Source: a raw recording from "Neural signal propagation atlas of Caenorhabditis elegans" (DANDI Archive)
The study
The authors activate single head neurons of immobilized, awake C. elegans one at a time with a cell-sized two-photon spot, usually about every 30 s, while imaging calcium across the head, to map how activity passes between neurons and compare this with the anatomical wiring.

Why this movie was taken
It is one of many recordings collected for the atlas, not chosen for what it shows. Worm 62 is a young adult, wild-type background (AML462), expressing nuclear GCaMP6s (brighter with more calcium) and the light-activated actuator GUR-3/PRDX-2 throughout its neurons. Left: fluorescence; small spots are neuronal nuclei, much larger blobs probably not neurons. Right: dF/F against the first 7 s, orange up, blue down, saturating at ±60%, each frame averaged with the one before. A ring marks the laser's aim (35% from left, 24% from top of each panel), red during the pulse at neuron ADER, 7.6 to 8.1 s. A flash only during the pulse can be artefact. Frames are maximum projections of about 25 planes, 2 per second, 0 to 59.01 s, so nuclei at different depths can overlap. Motion and bleaching are uncorrected; movement gives paired orange and blue edges. No scale; the view may be rotated or mirrored.

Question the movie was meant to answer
Does calcium change in the targeted neuron or in other head neurons after the pulse, and if so where, when and in which direction?

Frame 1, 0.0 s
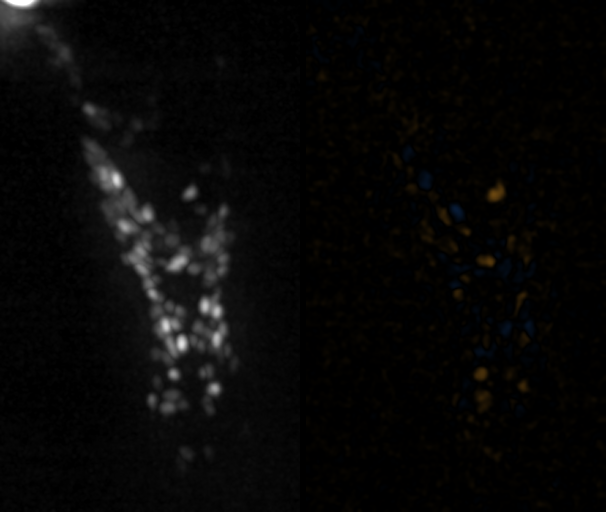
The nervous system on view is the head of an immobilized but awake young adult worm, where densely packed neuronal nuclei carry GCaMP6s, so their brightness follows calcium but their axons stay unseen. These neurons normally signal through graded or regenerative voltage changes that open calcium channels, and they communicate through synapses, gap junctions and diffusing neuropeptides and monoamines. The target, ADER, is one of a pair of ciliated, dopaminergic mechanosensory neurons; in other work this class helps slow worms on bacterial food. The pulse should drive GUR-3/PRDX-2 in ADER and test whether its calcium rises and which partners follow.

ADER lies among the sparse nuclei bordering the main ganglia, near a thin file leading to a large bright body, probably gut. Since ADE cells sit behind the nerve ring, that end is probably tailward.

Before stimulation, the network is spontaneously active but modestly so. A nucleus set apart between the two arms of ganglia and a few others are above their own 7 s mean, while several along the adjacent arm are below it. ADER's site is near its mean. Adjacent opposite-signed edges in the crowded ganglia probably include slight movement, but the isolated, wholly raised nucleus more likely reflects calcium.

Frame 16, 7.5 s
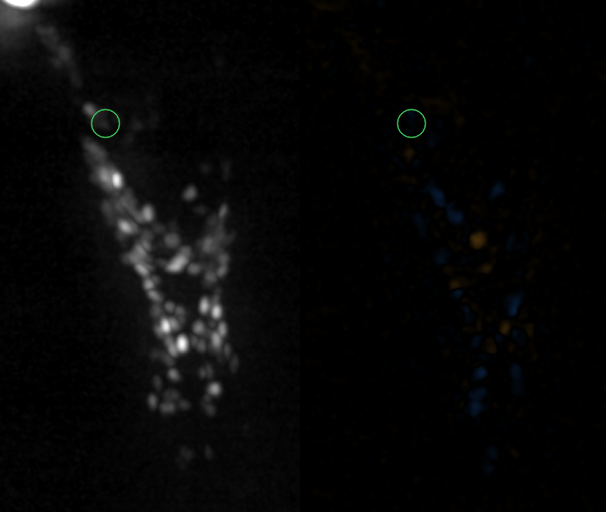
The network is still running on its own activity, because this frame comes just before the pulse. ADER, now under the aim ring, is dim and close to its mean, so it gives a quiet starting point.

The clearest change is in a small nucleus between the two arms of ganglia, which is near baseline at 6.0 s and wholly brighter, by about half, at 7.5 s. This is probably a spontaneous calcium rise, from intrinsic depolarization or synaptic input. Since it precedes the pulse, any continued brightness there cannot simply be credited to ADER. It needs to persist to rule out a focus shift.

Elsewhere, neighbouring nuclei along the ADER-side arm switch between above and below their means within a second or so, without a coordinated trend. The head as a whole scarcely moves sideways, so this probably reflects slight changes in sampled depth from sweep to sweep more than activity. I would also revise my first reading of the isolated nucleus: its excess vanishes at 0.5 to 1.0 s, returns by 1.5 s and is gone again by 2.5 s, too erratic for nuclear GCaMP6s, so depth explains much of it better than calcium.

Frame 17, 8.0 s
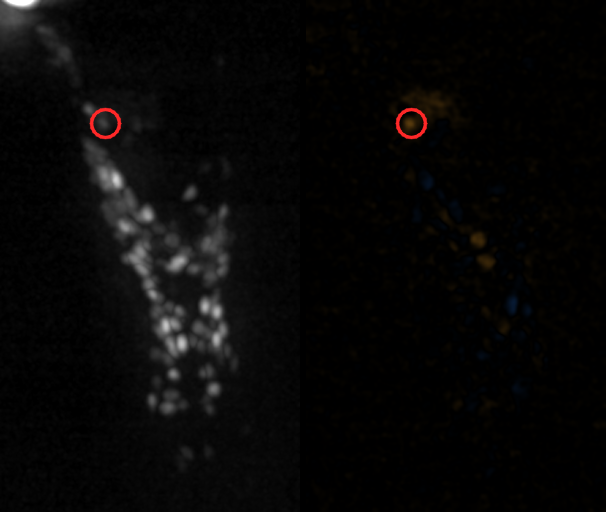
The pulse is now reaching ADER, and its nucleus roughly doubles in raw fluorescence, from dim and near baseline at 7.5 s. Two-photon light should engage GUR-3/PRDX-2, probably through light-generated peroxide, depolarizing ADER and letting calcium enter. It is too early to call this a calcium response: a diffuse haze appears at the same moment over neighbouring tissue without distinct nuclei, more like light excited by the laser than neuronal activity. If calcium is rising, ADER should stay bright after the pulse as the haze vanishes.

The small nucleus between the arms still looks raised in the dF/F, but only because the earlier frame is carried forward by averaging; in raw fluorescence it has already fallen back near its mean. The tissue just beside it, over the edge of a larger nucleus, is raised about equally in raw fluorescence at 7.5 and 8.0 s. Its rise therefore began before the pulse as well, so shared spontaneous input or a change in sampled depth is more plausible than signalling from ADER. The rest of the head shows no coordinated response.

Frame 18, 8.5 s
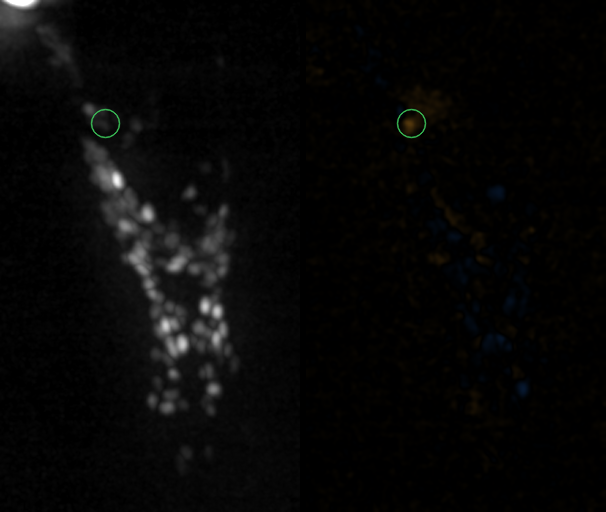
The pulse has just ended, and ADER is not yet carrying a visible calcium response. Its nucleus is still modestly above its mean in the dF/F, about as at 8.0 s, but that value includes the pulse frame, and in raw fluorescence ADER has dropped back to its resting brightness. The neighbouring haze is fading too, so the flash during the pulse was mostly laser-excited light. If GUR-3/PRDX-2 has depolarized ADER, calcium may still build, because nuclear GCaMP6s lags membrane voltage; the next second or two should tell.

The small nucleus between the arms keeps only a weak excess, roughly 15%, and its larger neighbour is near its mean. The sharp peak at 7.5 s fell too fast for nuclear GCaMP6s decay, so much of it was probably sampled depth. A modest spontaneous rise that began before the pulse remains possible beneath it.

The isolated nucleus and several farther along the head are slightly below their means. This could be early inhibition, but the isolated nucleus was already about 30% down at 7.0 s, so the pulse did not start its drop. No downstream partner has convincingly responded.

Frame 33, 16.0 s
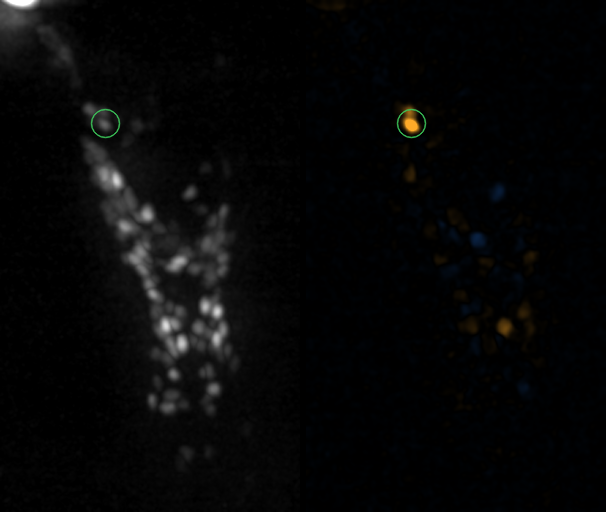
ADER has now mounted a genuine calcium response. After returning to rest at 8.5 s, its nucleus climbs from about 9.5 s, passes the display limit near 12 s and reaches almost four times its resting brightness in raw fluorescence at about 14 s, then levels off to 16.0 s. The haze has gone, so residual laser-excited light cannot explain this. The slow rise after a half-second pulse probably combines lingering peroxide signalling through GUR-3/PRDX-2, prolonged calcium entry and the lag of nuclear GCaMP6s.

A second spot rises just beside ADER toward the gut, from about 12.5 s. It could be a coupled neighbour, a neighbour directly reached by the light, or another part of ADER.

In the ganglia farther from ADER, one nucleus climbs gradually from about 9 s to some 40% above its mean, through sweep-to-sweep flicker. It is a candidate excited partner, although it was drifting upward slightly before the pulse. A small nucleus between the arms, raised since 7.5 s, falls from about 10 s to some 30% below its mean, consistent with inhibition or the end of spontaneous activity. The isolated nucleus stays low, but its dip began before the pulse.

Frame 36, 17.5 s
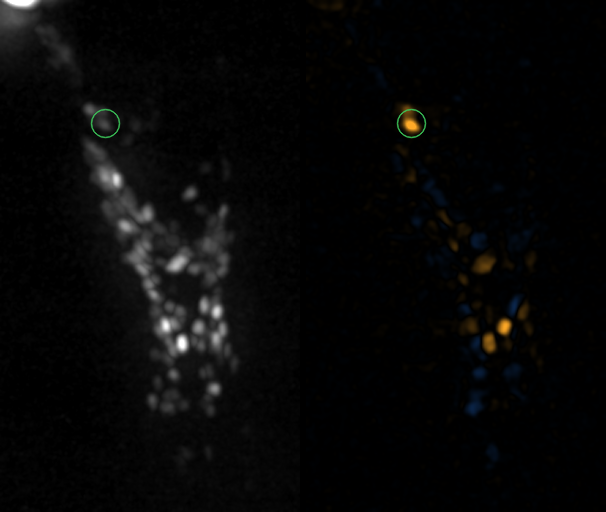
ADER is past its calcium peak. Its nucleus remains beyond the dF/F limit about 9 s after the pulse, but raw fluorescence has fallen from its 14 to 16 s plateau, so removal now outpaces entry. The spot beside it toward the gut is still strengthening, giving it a slower course than ADER's own nucleus.

A small cluster in the ganglia far from ADER brightens together. The candidate excited partner climbs from modestly raised at 16.5 s to near the display limit at 17.0 s, a close neighbour rises with it, and a larger nucleus between the arms becomes wholly raised. Such a late rise could reflect multi-step synaptic transmission or slow dopamine or neuropeptide signalling, but also spontaneous co-activity. Sampled depth probably explains most of the jump: nuclei at the far end drop at the same moment, paired edges appear along the ADER-side arm, and the head barely moves sideways. Beneath it, the candidate continues the gradual climb it began earlier. Its neighbours must stay bright to count.

The isolated nucleus is briefly back near its mean, weakening the case for its inhibition, whereas the small nucleus between the arms stays low.

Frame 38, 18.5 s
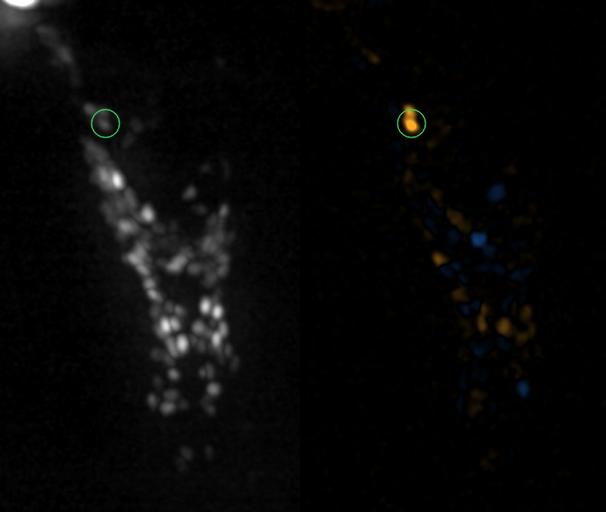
ADER is holding much of its calcium response while the apparent wave in its possible partners collapses. ADER stays beyond the display limit about 10 s after the pulse, consistent with prolonged GUR-3/PRDX-2 drive and slow nuclear GCaMP6s clearance. The spot beside it toward the gut has about doubled since the start and is still gaining as ADER eases. The bright nucleus adjoining it keeps its position and brightness, so the spot is not that cell shifting. It behaves as a second calcium source, perhaps a coupled neighbour, a cell grazed by the light, or another part of ADER.

Most of the distant cluster fails the persistence test. The candidate partner falls from near the limit to about 40% above its mean within a second, its neighbour loses its excess, and the large nucleus between the arms returns to about its mean. The far-end nuclei that had dropped also partly reverse, so the coordinated brightening was probably a change in sampled depth. The candidate alone retains a clear excess, matching its gradual rise before that jump.

The small nucleus between the arms keeps falling, now about 45% below its mean, so inhibition or waning spontaneous activity remains possible. The isolated nucleus dips again, but its decline predates the pulse.

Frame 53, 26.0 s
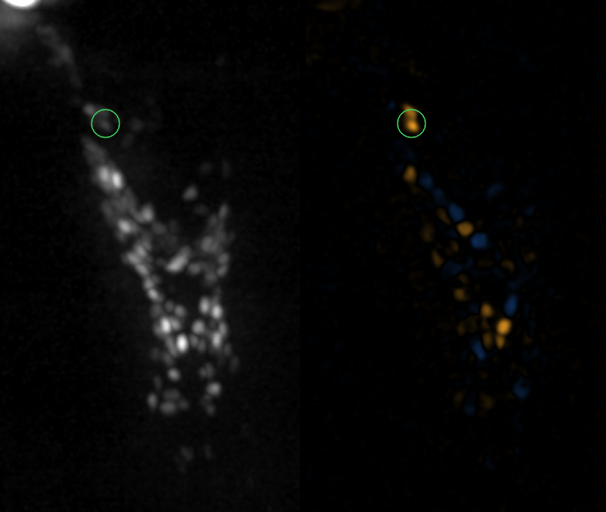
ADER is now clearing its calcium. Its nucleus stays near the display limit until about 20 s, then fades gradually to roughly 40% of its peak rise by 26.0 s, 18 s after the pulse. Pumps and exchangers are probably removing calcium as the GUR-3/PRDX-2 drive wanes, with slow GCaMP6s unbinding lengthening the decay. The small lift after 25.0 s is within the flicker.

The spot beside ADER toward the gut peaks only at about 20 to 21 s and fades more slowly, keeping about 70% of its peak rise. This lag suggests a separately driven compartment or cell rather than spill of ADER's glow.

The candidate partner keeps its gradual climb, reaching about 60% above its mean. Its course, starting soon after the pulse and still rising as ADER declines, suits slow dopamine or neuropeptide signalling or a multi-step route, though spontaneous activity fits too. Two nuclei near it also rise over these seconds, as does the ADER-side neighbour of the small nucleus, so it is no longer a lone case.

The small nucleus between the arms levels off at about half its resting brightness, consistent with inhibition or ended spontaneous activity. Alternating changes along the ADER-side arm are probably mostly sampled depth.

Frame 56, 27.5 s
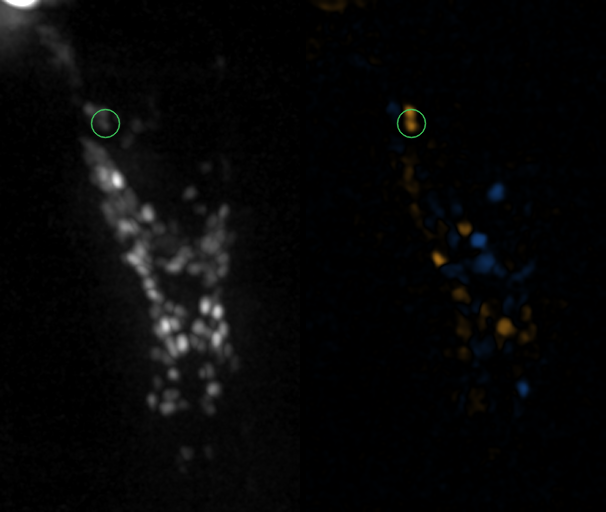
ADER continues to clear its calcium, remaining above its mean about 19 s after the pulse but fading slightly from 26.0 s, as expected while pumps and slow GCaMP6s unbinding work against a waning drive. The spot beside it is still raised, now comparably to ADER in the dF/F.

The candidate partner looks brightest at 26.5 s and weaker by 27.5 s, but the surrounding nuclei flicker with it and such a loss is too fast for nuclear GCaMP6s. Its underlying excess is holding at about 60%.

The new change is a drop between the arms: the large nucleus goes from near its mean at 26.0 s to wholly below it at 27.5 s and dims in raw fluorescence. The isolated nucleus deepens its dip over the same interval, and the smaller nucleus stays low. Inhibition or waning spontaneous input could lower calcium together in these cells. However, the ADER-side arm simultaneously becomes raised along its outer margin and lowered on its inner side, so a change in sampled depth is at least as likely. Only persistence would favour calcium.

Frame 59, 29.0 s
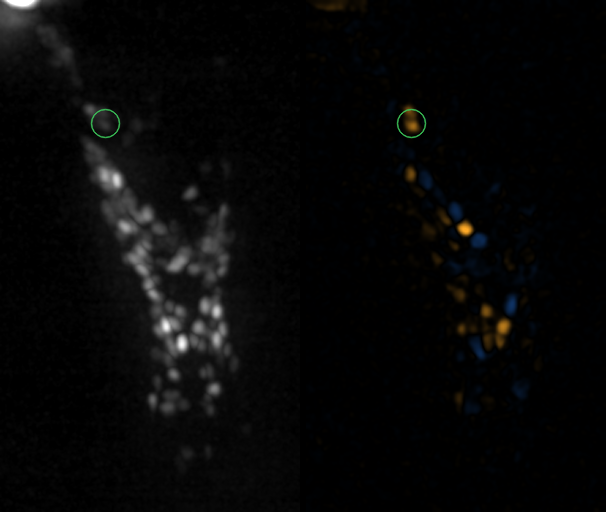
ADER is still holding residual calcium about 21 s after the pulse. Its nucleus stays moderately above its mean with no clear further fall, so clearance is now slow enough to be hidden by flicker. The spot beside it also remains raised.

The drop between the arms mostly fails the persistence test: the large nucleus is nearly back at its mean by 28.5 s, and the isolated nucleus has largely recovered by 29.0 s. A strong shared inhibition is therefore unlikely, and sampled depth fits better. The smaller nucleus alone stays low.

Its immediate neighbour on the ADER side climbs from modestly raised at 28.0 s to beyond double its resting brightness at 29.0 s. Part of this jump is flicker, but the nucleus had been rising for several seconds, so a late calcium rise, spontaneous or through slow signalling, is likely.

The candidate partner swings between weaker and stronger values while keeping an excess of about 60%, so it shows no sign of cresting and falling yet.

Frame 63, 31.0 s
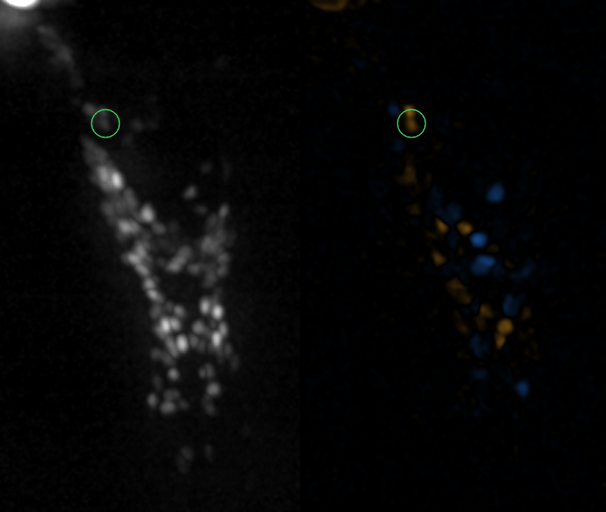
ADER is in the tail of calcium clearance: its nucleus fades from moderately to weakly raised by 31.0 s, 23 s after the pulse, with roughly a fifth of its peak rise left for pumps and slow GCaMP6s unbinding to remove. The spot beside it keeps about 60% of its own peak and now matches or exceeds ADER in dF/F, so its calcium outlasts ADER's.

The candidate partner is beyond the usual range at 29.5 s and much weaker by 31.0 s, as adjacent nuclei brighten and fade with it. Most of that swing is probably sampled depth, but its smoothed excess is now starting to decline from its broad maximum.

The ADER-side neighbour of the small nucleus remains clearly raised, by roughly 70% on average, so its late rise is more than a momentary shift. The small nucleus stays about half as bright as at rest. The large and isolated nuclei fall again from about 30 s, the large one dimming in raw fluorescence, as they did together near 27.5 s. Such recurrence could mean shared spontaneous activity, but repeated depth changes would look the same, and nothing ties it to ADER.

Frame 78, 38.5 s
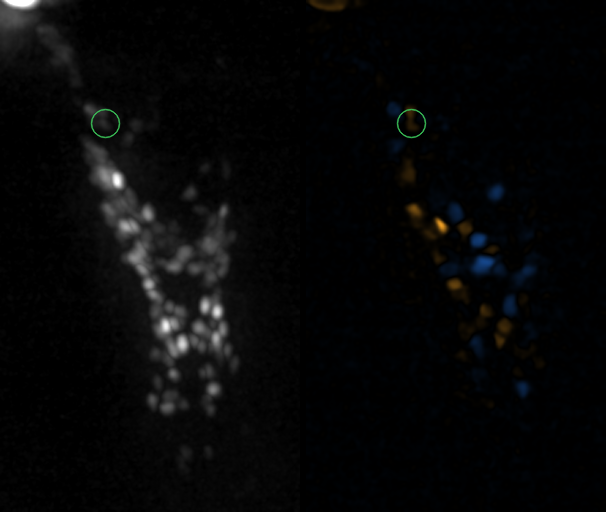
ADER has all but returned to rest. Its nucleus fades to only faintly above its mean by 38.5 s, about 30 s after the pulse, so most of the calcium has been cleared without a visible rebound. The spot beside it clears later, still holding over a third of its peak rise.

The candidate partner is also winding down, from about 50% to 30% above its mean. A swing near the display limit at 33.5 s, when neighbours rise and far-end nuclei fall, is probably sampled depth. Its broad rise and gradual fall still fit a slow or spontaneous calcium event. A nucleus close to it, raised since about 22 s, holds at roughly 40%.

The large nucleus between the arms now sinks steadily to about 40% below its mean, and a nucleus in the opposite arm falls with it. With the small nucleus also low, this could be reduced excitation or inhibition; bleaching is unlikely, because the head's typical nucleus dims by only about 2%. The late onset ties it weakly to ADER. At the outer edge of the ADER-side arm, another nucleus climbs to over 40%. The head is not displaced sideways, so these slow opposite trends are probably activity or a gradual depth drift.

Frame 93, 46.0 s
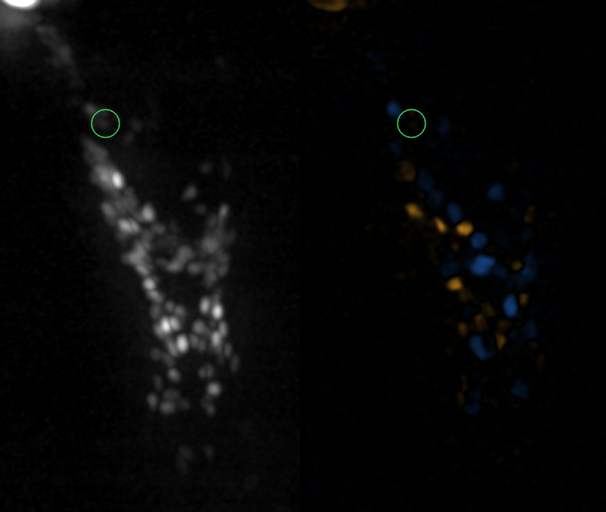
ADER has completed its calcium response: the last faint excess in its nucleus lingers to about 41 s, fades through 43.5 s and is gone by 45.0 s, about 37 s after the pulse. It shows no undershoot, so pumps and exchangers have apparently restored resting calcium without rebound inhibition. The slower spot beside it has faded close to rest too.

The rest of the head is holding a patchwork rather than relaxing with ADER. The large and small nuclei between the arms stay about 40 to 50% below their means, while nuclei on the outer ADER-side arm stay raised, one peaking at roughly 70% near 42 s before easing. Uniform bleaching cannot produce both signs and the head is not displaced sideways, so slow spontaneous activity or a gradual depth drift is more likely. The isolated nucleus remains low throughout.

Several nuclei in the far ganglia brighten together at 42.0 s but have mostly faded by 43.5 s, too briefly for convincing recruitment and probably sampled depth. The candidate partner has drifted down to near its resting level, while its neighbour remains raised.

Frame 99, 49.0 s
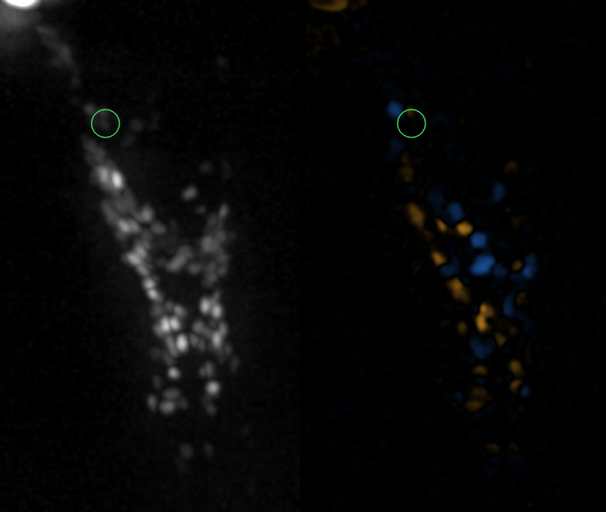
ADER stays at rest, its nucleus near its mean about 41 s after the pulse; the faint excess at the edge of its site from 48.0 s is within the flicker, so there is no second calcium rise or delayed undershoot.

The most sustained change is in two adjacent nuclei in the ganglia far from ADER, which go from weakly raised at 46.0 s to clearly raised by 48.0 s and hold to 49.0 s. The ADER-side neighbour of the small nucleus is rising again as well, from about 70% to nearly double its resting brightness on average, through dips at 46.5 to 47.0 s that the isolated nucleus shares. With ADER's calcium already cleared, these rises are more likely spontaneous co-activity than relayed drive.

At 49.0 s the far end of the head begins to slide toward ADER, farther than the ganglia nearer ADER do, which suggests the start of a small muscle contraction. This contributes to the new raised edges there. The large and small nuclei between the arms stay low throughout, so their state is stable.

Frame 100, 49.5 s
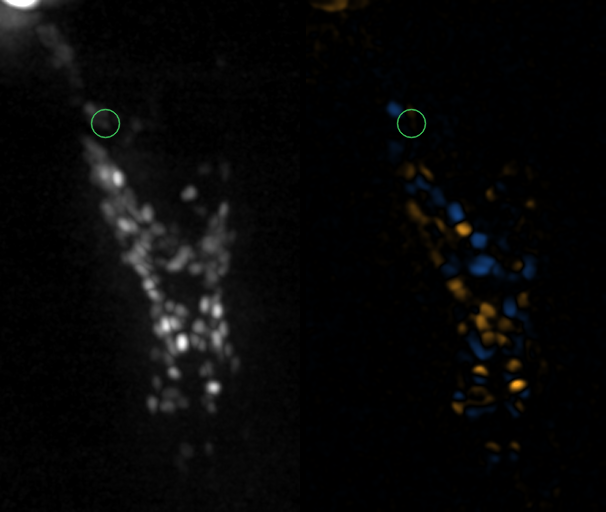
The head is contracting slightly along its axis over this half second, and some neurons may be firing with it. The far end slides toward ADER about three times as far as the ganglia nearer ADER, a graded shortening that suggests a brief muscle twitch rather than a rigid slip. It gives several far nuclei a raised edge facing ADER and a lowered edge behind it.

One far nucleus jumps to near the display limit and brightens by over 40% in total fluorescence, more than a small sideways shift would produce, though a lowered flank shows that movement contributes. The isolated nucleus goes from lowered to a weak raised-and-lowered pair, and its total fluorescence also rises. Calcium can rise this fast in a synchronous burst, but a depth change during the twitch could mimic it, so both must stay bright after the head relaxes to count.

The large and small nuclei between the arms stay low, and the small one's ADER-side neighbour stays raised, through this shift. That slightly favours a real difference in activity for them, although frame averaging carries part of the signal over. The two adjacent raised nuclei also persist. ADER remains at rest.

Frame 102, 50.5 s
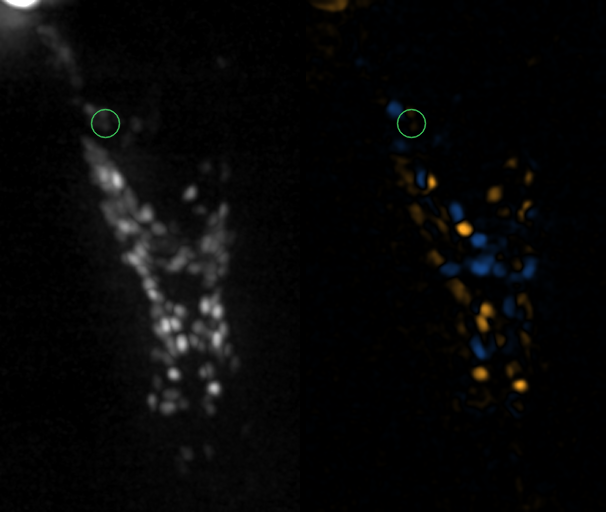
The head is relaxing from its twitch, while several neurons that brightened with it stay bright. The far nucleus that jumped at 49.5 s remains over 40% above its mean through 50.5 s as its lowered flank fades. A second far nucleus changes from a raised-and-lowered pair to raised across its width, about 60% above its mean, and brightens in raw fluorescence. The isolated nucleus, lowered until 49.0 s, is wholly raised by 50.0 s and still raised at 50.5 s.

By then the far end has recovered about two-thirds of its displacement. Brightness that outlasts the movement favours a synchronous calcium rise in these three neurons, perhaps tied to the command or the sensory feedback of the contraction, over a simple shift. A depth change remains possible, and one second is too short to decide. A new side-by-side pair near ADER on its arm is more clearly movement.

The two adjacent raised nuclei persist while others around them fade by 50.5 s. The large and small nuclei between the arms stay low and the small one's ADER-side neighbour stays raised, so these are more stable differences. ADER remains at rest.

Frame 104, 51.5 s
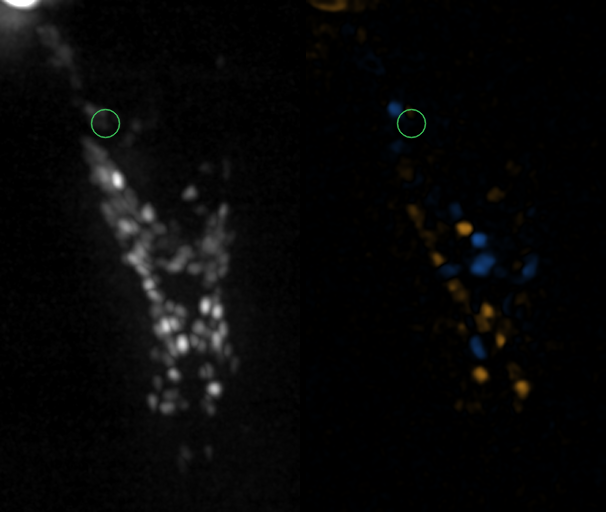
The head has settled back from its twitch, but the neurons that brightened with it remain raised, which favours real activity. The side-by-side pair on the ADER-side arm breaks up by 51.0 s and has nearly vanished by 51.5 s, and many mixed edges in the far ganglia fade with it, as expected once the tissue is back near its reference position.

The two far-end neurons keep their excess across their full width as those edges fade, and the isolated nucleus is still raised at 51.0 s before weakening. A synchronous calcium rise in these cells fits better than displacement, which has largely ended, although the dips in one far neuron at 51.0 s and the other at 51.5 s show that sampled depth still flickers. The two adjacent raised nuclei are now weakening, the one farther from ADER more so.

The large and small nuclei between the arms stay low, and the small one's ADER-side neighbour stays raised though weaker. ADER remains at rest, so its response does not explain these late changes directly.

